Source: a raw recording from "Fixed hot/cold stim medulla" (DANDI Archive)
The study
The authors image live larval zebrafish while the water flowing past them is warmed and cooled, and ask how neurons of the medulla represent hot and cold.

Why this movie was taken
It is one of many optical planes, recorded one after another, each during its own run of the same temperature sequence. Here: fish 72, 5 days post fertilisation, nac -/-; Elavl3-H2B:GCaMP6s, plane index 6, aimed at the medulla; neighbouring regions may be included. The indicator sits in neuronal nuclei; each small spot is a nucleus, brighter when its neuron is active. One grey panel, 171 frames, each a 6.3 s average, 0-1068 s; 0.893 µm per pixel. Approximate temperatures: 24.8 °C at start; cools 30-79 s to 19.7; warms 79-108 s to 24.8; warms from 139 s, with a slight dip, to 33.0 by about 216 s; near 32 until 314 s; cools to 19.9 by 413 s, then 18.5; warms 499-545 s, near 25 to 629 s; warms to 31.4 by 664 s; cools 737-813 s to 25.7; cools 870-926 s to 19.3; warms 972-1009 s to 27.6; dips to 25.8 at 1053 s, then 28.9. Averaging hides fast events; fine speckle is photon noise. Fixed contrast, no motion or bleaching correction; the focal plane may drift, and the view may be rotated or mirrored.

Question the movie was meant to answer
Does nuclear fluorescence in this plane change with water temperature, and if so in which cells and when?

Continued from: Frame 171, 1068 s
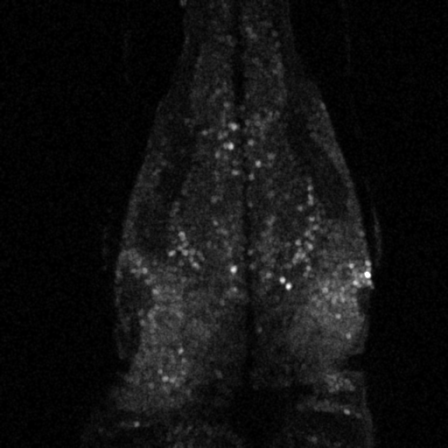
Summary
Thermosensory input probably reaches these hindbrain neurons from skin afferents, and H2B-GCaMP6s reports their slow calcium response. The dense lateral group is the clearest responder. It brightened in all four coolings (by 63, 339-402, 798 and 886-905 s), stayed active through the cold hold to 490 s, and dimmed with warming by 82, 515-521 and 986 s. It also lost part of its activity while the water drifted slowly from 25.7 to 24.5 °C (817-854 s), so it probably combines a phasic response to cooling with a tonic response to deeper cold. Rostrolateral nuclei opposite and medullary neurons, including the caudal-most in the later coolings, joined more weakly.

A small rostromedial set was bright during warming (144-163, 226-258, 635-741, 999-1011 and 1062-1068 s). The lateral chains were active in both heat and cold, so arousal or motor state may drive them.

Seven times (6, 113, 214, 346, 540, 666 and 993 s) much of the hindbrain flashed and then faded in place over the next frames, probably bursts accompanying movement.

The plane also drifts slowly with thermal history: cold frames resemble other cold frames and warm frames other warm ones, and some warm frames reach the depth of a plane two indices away. This can mimic tuning.

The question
Yes for some cells. Nuclear fluorescence changes with temperature, most convincingly in the dense lateral group: it is intense at 402 s and mostly a diffuse glow at 547 and 1068 s. Its rise is gradual and largely in place, and two neighbouring planes of the same fish show corresponding lateral regions brightening on both sides in the same coolings, so drift cannot be the main cause. Medullary recruitment by cold is likely (383-415, 898-930 s). Warm drive is tentative: the rostromedial pair appears with each warming and fades with held heat or cooling, but its depth changes too. The bursts are real activity, yet they cannot be assigned tuning. Single-cell tuning needs motion-corrected traces.

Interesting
1. The dense group shows hysteresis: near 21 °C it is intense during cooling but collapses during warming. Adapting afferents or warm-driven inhibition could explain this. Slow indicator clearance would act in the opposite direction on warming, so I am fairly confident of the pattern. Matched ramps at several rates, with volumetric imaging and afferent recording, would test it.

2. The lateral chains are active at both extremes and at a steady 25 °C (572 s), and weaken during held heat. They could carry arousal, locomotor drive or convergent hot and cold input. Confidence is low to moderate. Tail recording, then imaging under paralysis with fictive motor recording, would separate these.

3. Hindbrain-wide bursts recur, four of seven within about 6 s of the end of a warming and a fifth during warming. The same nuclei light up at 113 and 540 s, and most remain visible in the next frame, fading about as fast as the known 3.5-4.1 s decay of H2B-GCaMP6s [PMC8154985] allows. Neighbouring planes and another fish show similar bursts at other moments, so they are not locked to the protocol. Confidence that they are real activity is high; that warmth-evoked struggling causes them is moderate, as smearing along the body and the one-frame loss of caudal nuclei at 346 s suggest movement. Tail video with the same ramps, and fictive motor recording in a paralysed fish, would test this.

